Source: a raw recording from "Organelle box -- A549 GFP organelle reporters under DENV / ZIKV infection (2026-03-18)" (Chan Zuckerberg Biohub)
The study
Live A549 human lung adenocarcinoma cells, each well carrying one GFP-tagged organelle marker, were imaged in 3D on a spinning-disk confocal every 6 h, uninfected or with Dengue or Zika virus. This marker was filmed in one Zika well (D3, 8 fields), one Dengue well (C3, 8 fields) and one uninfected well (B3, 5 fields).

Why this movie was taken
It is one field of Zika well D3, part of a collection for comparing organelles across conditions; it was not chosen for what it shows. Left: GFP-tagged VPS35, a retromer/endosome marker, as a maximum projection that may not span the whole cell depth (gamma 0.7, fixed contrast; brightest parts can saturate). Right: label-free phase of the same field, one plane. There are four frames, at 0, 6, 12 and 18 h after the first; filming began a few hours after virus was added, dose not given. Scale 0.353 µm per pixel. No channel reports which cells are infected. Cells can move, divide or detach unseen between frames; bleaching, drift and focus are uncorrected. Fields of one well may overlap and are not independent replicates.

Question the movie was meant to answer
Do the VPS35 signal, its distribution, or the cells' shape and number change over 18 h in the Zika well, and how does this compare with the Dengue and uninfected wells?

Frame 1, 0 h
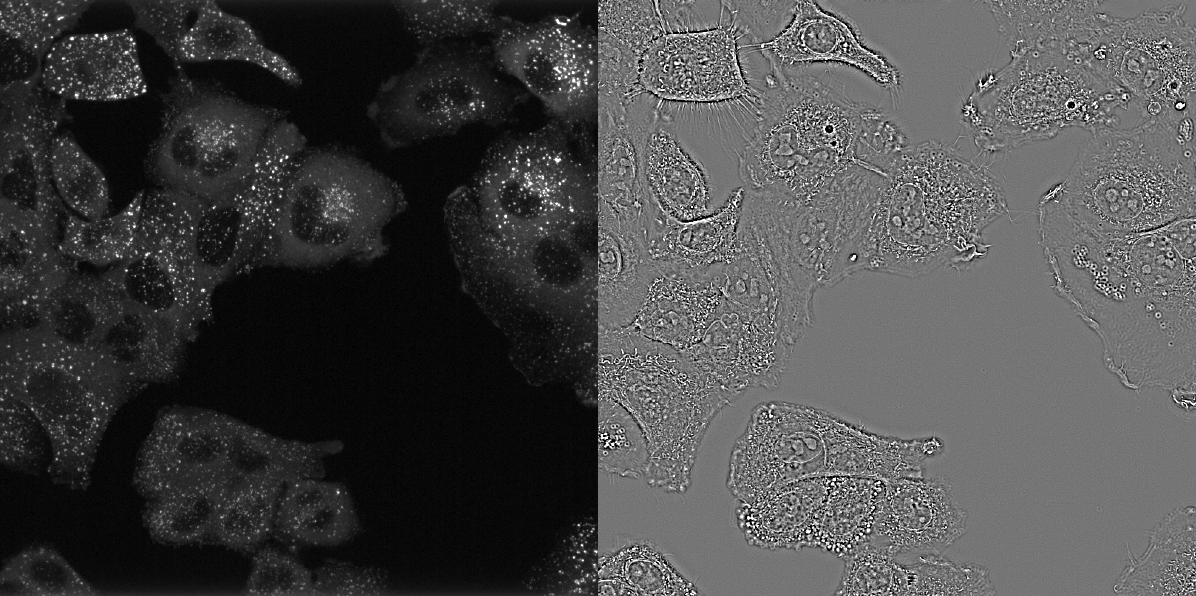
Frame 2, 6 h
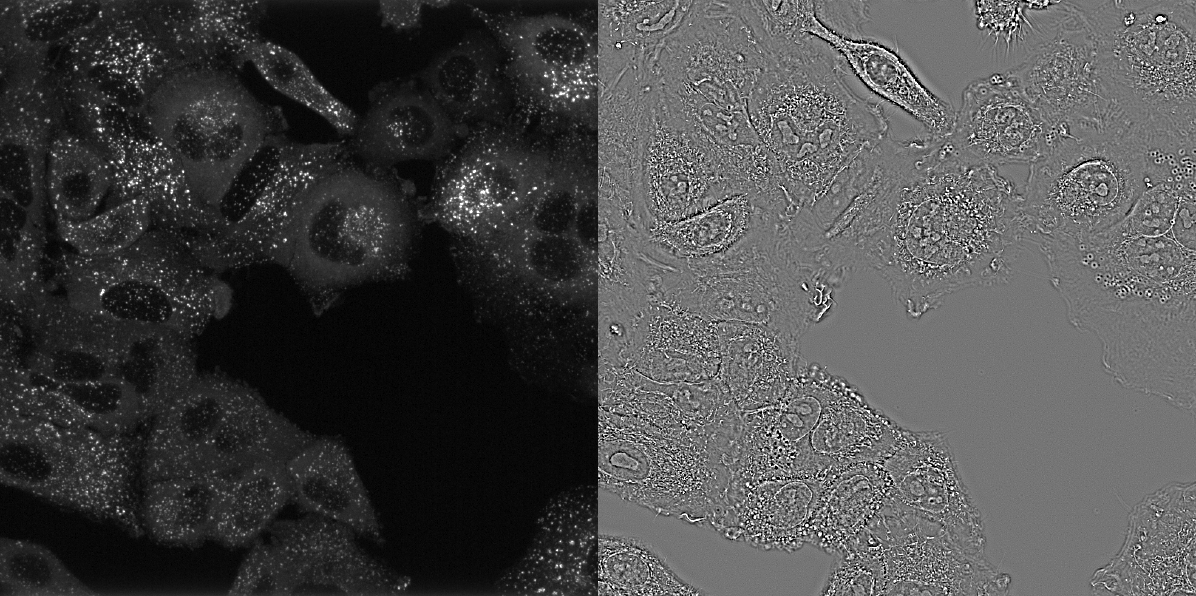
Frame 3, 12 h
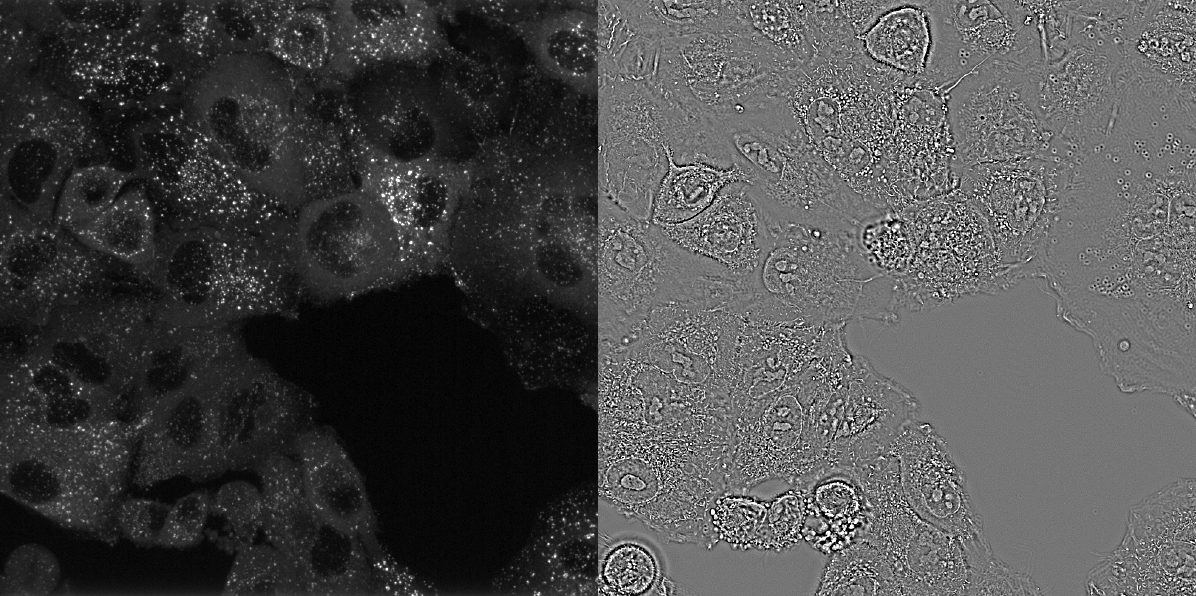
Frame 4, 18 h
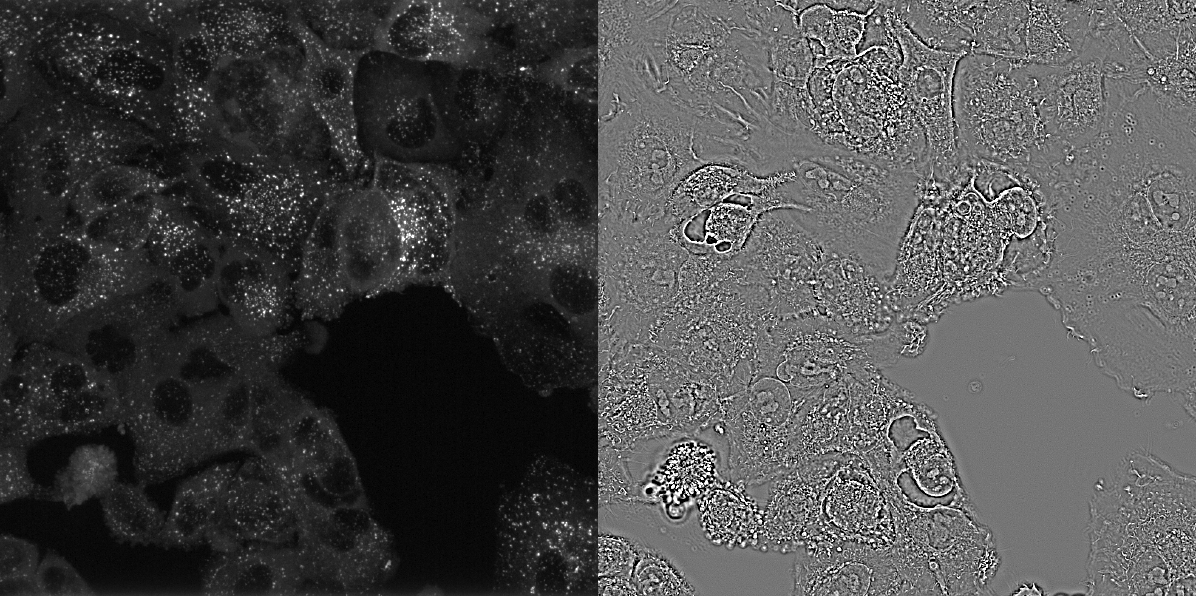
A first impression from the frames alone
The cells with indented nuclei and fine retromer clusters at 0 h appear to be the ones that become thick, lobed and flanked by clear spaces at 18 h. Seen: from 0 h these cells share a notched or horseshoe-shaped (or paired) nucleus around a fine VPS35 cluster, and a brighter diffuse pool than most neighbours. Their clusters loosen and fade at each step. By 18 h the phase positions matching both cells hold thick, granular, lobed material beside smooth-edged clear spaces, while many coarse-puncta neighbours stay flat. The notes describe cluster fading and late lobing separately; the possible novelty is that an early endosome and nuclear state may predict later fate. Established knowledge: Zika can build juxtanuclear ER and cytoskeletal factories that indent the nucleus. Inference: these could be early-infected cells, or binucleate or polyploid cells that tolerate crowding poorly. Having the phenotype already at 0 h favours the pre-existing explanation unless infection was well advanced. Only two cells, and tracking across 6 h gaps is uncertain.

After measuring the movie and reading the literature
Notched-nucleus cells do not clearly foretell later lobing
In one Zika-well field, 2 of 3 clearly notched cells with clustered endosomes end up thick and lumpy beside clear spaces 18 hours later, but the third stays flat and at least two cells without that starting look end much the same way, so a link between early look and later fate is not supported by so few cells.

The claimed link has not had its proper test: no blinded scoring of all fields, and no infection, membrane or DNA label. The small count that could be made is uninformative. In the main field 2 of 3 clearly notched, clustered cells ended lobed, against 3 of 6 other followed cells, all hand-picked (Fisher p = 1.0).

What is seen is real. At the first frame one large A549 cell has a C-shaped nucleus and its neighbour a paired or notched one. Each cups a compact cluster of VPS35 endosomes, with about twice the field's average diffuse signal. At 18 h both positions show thick granular material beside rimmed clear spaces, and phase texture rises by 14.5 and 13.2, robust to window placement. Field-wide median texture hardly changes, so a general focus shift is unlikely.

Three things weaken the link. A third cell with an endosome cluster in its nuclear notch becomes a clear horseshoe and stays flat. A small cell without notch or cluster ends among clear lumens. And the lobes at the central cell lie over a coarse-puncta neighbour whose texture rises as much, although overlap in the projection may contribute. One more lobed cell, first taken as a counterexample, proves on enlargement to have a C-shaped nucleus at 0 h. Counting it with the class gives 3 of 4 against 2 of 5, which favours the first reader slightly but settles nothing.

Fading is real in the upper cell. It is not stepwise in the central one, and several other cells fade similarly, with bleaching uncorrected.

The cause of the notch is untested. Zika factories do make nuclei bean-shaped, but mature ones were found in 23% of infected astrocytoma cells at 12 h and 79% at 24 h, and in HeLa they rise from 16 h. A full notch a few hours after virus therefore favours a pre-existing cell state (inference). Against that, no deep horseshoe was noticed in the two uninfected fields.

The cause of the clear spaces is also untested. They recur by eye in 1 of 2 other Zika fields and were not seen in one dengue and two uninfected fields, one well per condition. Virus-induced vacuoles are known for Zika. Cell-in-cell entry and gaps between overlapping cells are equally open.

The nearest opened paper is PMC8699624. No paper accompanies the record, and no study of VPS35 in flavivirus-infected cells appeared in two searches. What is left as new is only an unsupported hypothesis about fate.

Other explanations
1. Early-infected cells whose viral ER factory indents the nucleus and which then deteriorate first (about 25%). For: Zika and dengue factories make nuclei bean-shaped (PMC8699624); Zika well; no deep horseshoe noticed in uninfected fields. Against: notch complete in the first frame, a few hours after virus by the archive's account, whereas mature factories were in 23% of infected SNB19 cells at 12 h and 79% at 24 h and rise from 16 h in PMC10754076; D has the notch without the fate. No infection marker.
2. Binucleate or polyploid cells that tolerate crowding poorly (about 15%). For: paired nucleus in U; cover rises 0.62 to 0.84. Against: binucleate ZIKV_6 and uninfected cells stay flat; S3 is small.
3. Focus or projection as the source of the whole finding (about 5%). Against: rims agree with GFP-dark lumens in S4 and ZIKV_6 and the field-wide median phase texture is stable.
Nature of the clear spaces, a separate question: virus-induced vacuoles (about 35%; known for Zika, a check, but these are few and large), cell-in-cell entry (about 25%; rounded body with crescent lumen), or fluid-filled gaps between retracting or overlapping cells (about 40%; at U and C the spaces lie between or over neighbours).

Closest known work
Nearest: PMC8699624 (opened in passages). In fixed SNB19 cells Zika condenses the ER into a toroidal factory beside a concave, 'bean-like' nucleus, with centrosome and Golgi associated; dengue similar. Same: juxtanuclear structure in a nuclear concavity. Differs: ER and viral markers, no retromer, no fate of individual cells in the passages read. Left as new: only a possible, unsupported link between a VPS35 cluster in a notch and later lobing.
PMC10754076 (opened): live ER factories converging by the nucleus from 16 h; HeLa time-lapse, ER marker; no later fate in passages read.
PMC13517270 (opened): NS3 alone builds the compartment; no fate.
PMC6971992 (review, opened): Zika ER-derived vacuoles and paraptosis-like death, citing Monel 2017 (not opened); no early predictor.
PMC9431523 (opened): Zika-infected A549 impedance declines with rounding from about 24 h; bulk.
PMC7563411 (review, opened): entosis morphology; no virus.
Retromer searches returned no study of VPS35 in flavivirus-infected cells among the results shown.

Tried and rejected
Automatic nuclear solidity outlined mostly cell edges; its counts are not used. Automatic clear-space detector found 1 of several visible cavities in main and false hits in uninfected fields; it failed its positive control and is not used as a negative. Clear spaces were therefore scored by eye, unblinded. Whole-field punctate signal 0 to 18 h: main 20.2 to 16.5, ZIKV_6 24.3 to 18.7, ZIKV_1 23.8 to 19.4, DENV_4 20.8 to 16.4, uninfected 21.2 to 23.1 and 22.4 to 21.7. Dimming is thus not special to C and U, but bleaching is uncorrected, the uninfected wells have a black frame and each condition is one well, so no virus effect is claimed. My first reading of S4 as clearly un-notched was withdrawn after enlargement. Projection: GFP is a maximum projection, so overlapping cells and puncta above or below the nucleus merge; this could exaggerate C's late puncta and the mixing of C and E. Phase is one plane, so a focus shift could alter rims. Averaging in 30 px windows mixes neighbours, hence the radius and jitter checks; at the left coarse cell the rise depends on radius (12.9, 7.7, 3.9). No saturated pixels in the C and U windows.

